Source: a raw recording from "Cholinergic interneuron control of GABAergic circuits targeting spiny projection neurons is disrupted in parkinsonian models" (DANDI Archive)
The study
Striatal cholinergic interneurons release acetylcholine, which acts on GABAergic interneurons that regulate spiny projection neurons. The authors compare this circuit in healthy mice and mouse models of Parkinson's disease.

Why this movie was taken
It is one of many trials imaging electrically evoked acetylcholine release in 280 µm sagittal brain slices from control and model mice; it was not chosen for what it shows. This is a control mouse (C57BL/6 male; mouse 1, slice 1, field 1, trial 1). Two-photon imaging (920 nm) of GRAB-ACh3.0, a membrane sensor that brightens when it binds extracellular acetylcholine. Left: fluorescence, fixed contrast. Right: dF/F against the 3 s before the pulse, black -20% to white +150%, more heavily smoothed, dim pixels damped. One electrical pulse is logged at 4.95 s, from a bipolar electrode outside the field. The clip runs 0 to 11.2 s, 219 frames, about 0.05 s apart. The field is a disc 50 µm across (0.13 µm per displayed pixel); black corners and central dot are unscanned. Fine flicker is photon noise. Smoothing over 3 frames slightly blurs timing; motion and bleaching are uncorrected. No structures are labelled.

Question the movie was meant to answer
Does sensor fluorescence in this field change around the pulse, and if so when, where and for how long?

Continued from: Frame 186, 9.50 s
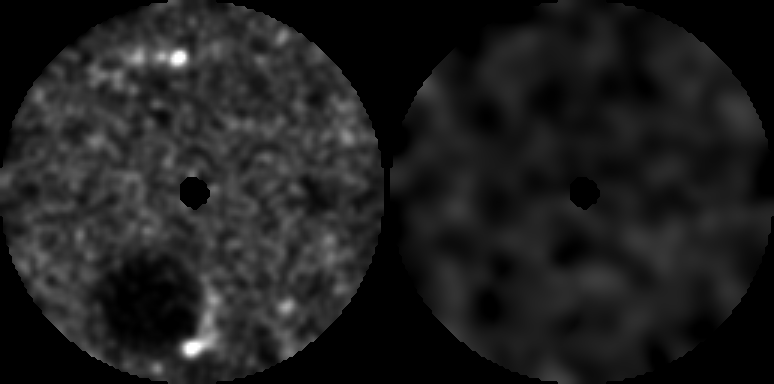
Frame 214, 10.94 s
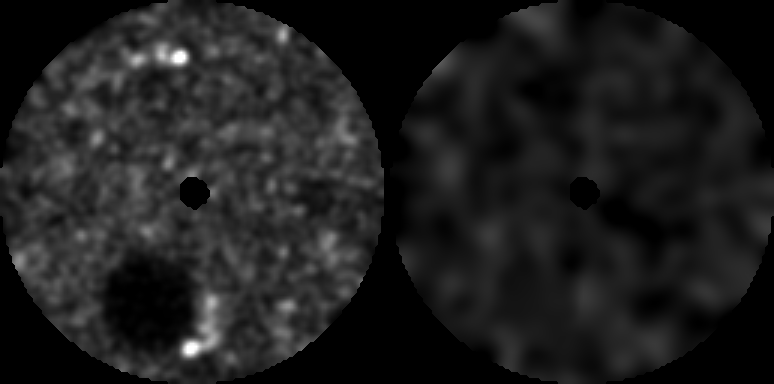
The striatal tissue remains at rest, and the sensor reports no second synchronous acetylcholine release up to about 6 s after the pulse. The neuropil stays at or a few percent below baseline. That small offset neither recovers nor clearly deepens, which fits slow bleaching better than a cholinergic pause.

Neuropil at the rim on the side away from the soma-like body is faintly raised at several moments, most clearly at 10.48 s. Its shape and position shift and it does not spread inward, so edge noise is likelier than release from a local axon. The low patch beside the field centre at 10.94 s is absent at 10.69 s, so it is not evidence of falling tone.

Overall, this control tissue shows one brief, nearly field-wide acetylcholine response, probably from many cholinergic axons recruited together, which was largely over within 0.8 s. Unsynchronised release could still continue below detection. The soma-like body, crescent and strand hold their places.

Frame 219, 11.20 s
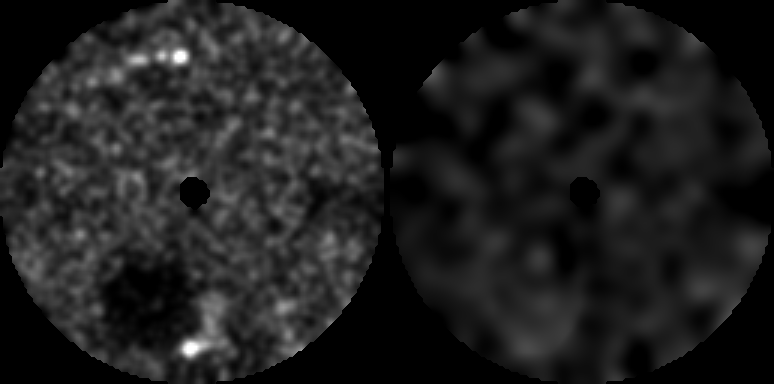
The striatal tissue is still at rest when the recording ends, about 6.25 s after the pulse, and the sensor reports no further synchronous acetylcholine release. The neuropil stays at or slightly below baseline. The low patch beside the field centre at 10.94 s has largely filled in within about 0.1 s, confirming that it was noise rather than a local loss of tone.

Mottling is coarser in the last frame, including a low area at the rim near the small sensor-poor spot. This is probably because smoothing has fewer frames to average at the end of the clip, so it does not suggest renewed cholinergic activity. The soma-like body, crescent and strand keep their places.

The evoked response therefore remains the only clear event. The sensor shows acetylcholine reaching these membranes, but not whether the pulse excited cholinergic axons directly or through other inputs, nor whether GABAergic interneurons responded.

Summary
Cholinergic interneurons are sparse, but their axons branch densely through striatal neuropil. The acetylcholine they release acts on neighbouring GABAergic interneurons and is hydrolysed by acetylcholinesterase. The membrane sensor reports its arrival and, with an unbinding delay, its loss.

Before the pulse the field dimmed by several percent over the first two seconds, as other slices in this study do, probably from early bleaching. One half of the field then rose by about 6% at 4.05–4.26 s, perhaps a small spontaneous release. A faint rise at 4.88 s was probably the evoked response smoothed backward in time. At 4.93–4.98 s the sensor brightened steeply across most of the neuropil, averaging close to +80% at its peak at 5.03 s, probably because the pulse made many axons release together. The signal had fallen by two-fifths at 5.19 s and by about three-quarters at 5.39 s, with a time constant near 0.28 s. About +6% remained at 6.01 s, and baseline was reached at about 6.5 s. The shrinking steps fit one brief release followed by clearance and unbinding. No second synchronous release or clear undershoot followed up to 11.20 s.

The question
Yes: sensor fluorescence rises at the pulse, nearly field-wide, and the movie answers this clearly for the main event. Frames at 4.88–5.03 s show the rise, 5.09–6.01 s the decay to a small tail, and about 6.5–11.20 s the sustained return to rest. Nine-tenths of the response is gone about 0.8 s after the pulse, and its faint tail ends at about 1.5 s. The soma-like body, crescent and brightest bead respond little, whereas the strand's dimmer beads respond strongly.

The answer is only partial on finer points. Smoothing limits onset to about one frame either side of the pulse. The centre leads the rim in other mice too, so that order probably reflects scan timing. Unbinding hides how quickly free acetylcholine disappears, although in other striatal slices inhibiting acetylcholinesterase lengthened this sensor's signal [PMC13449880]. One trial without a blocker cannot show reliability or which axons were recruited.

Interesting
1. The crescent beside the soma-like body gains only about 10% at the peak, while a punctum and strand beads of similar resting brightness gain about 60–90%. It is probably autofluorescent or poorly responsive material. Autofluorescent lysosomes occur in mouse glial and endothelial cells from 3 months of age [PMC10067636]. I am fairly sure of the weak response but not of its identity. Spectral imaging, unlabelled tissue and saturating acetylcholine would test this.

2. A punctum between the crescent and the rim peaks near +90%, much like the neuropil, but is still near +60% at 5.29 s when the neuropil averages +32%. It is about back to its resting brightness by 11.20 s. It is probably sensor-rich membrane where acetylcholine may last longer. Confidence in the slower decay is moderate to low, because a slight focus shift could contribute. Repeated trials, z-stacks and labelled cholinergic axons would help.

3. One half of the field brightens by about 6% at 4.05–4.26 s, without a pulse. This step is larger than any other stimulus-free half-field step in this recording after scanning settles, or in three others examined. It may be a few cholinergic axons firing nearly together. Confidence is low to moderate for a single weak event. Longer unstimulated recordings with and without tetrodotoxin or a muscarinic antagonist would test it.

4. No clear undershoot follows the response. The late level, about 3% below reference, does not recover, and a similar sag appears in other recordings, so it fits bleaching better than lost cholinergic tone. Confidence is moderate against a large dip and low against a small one. Averaged trials with bleaching correction and recordings from cholinergic interneurons could separate a missing pause from low tone.

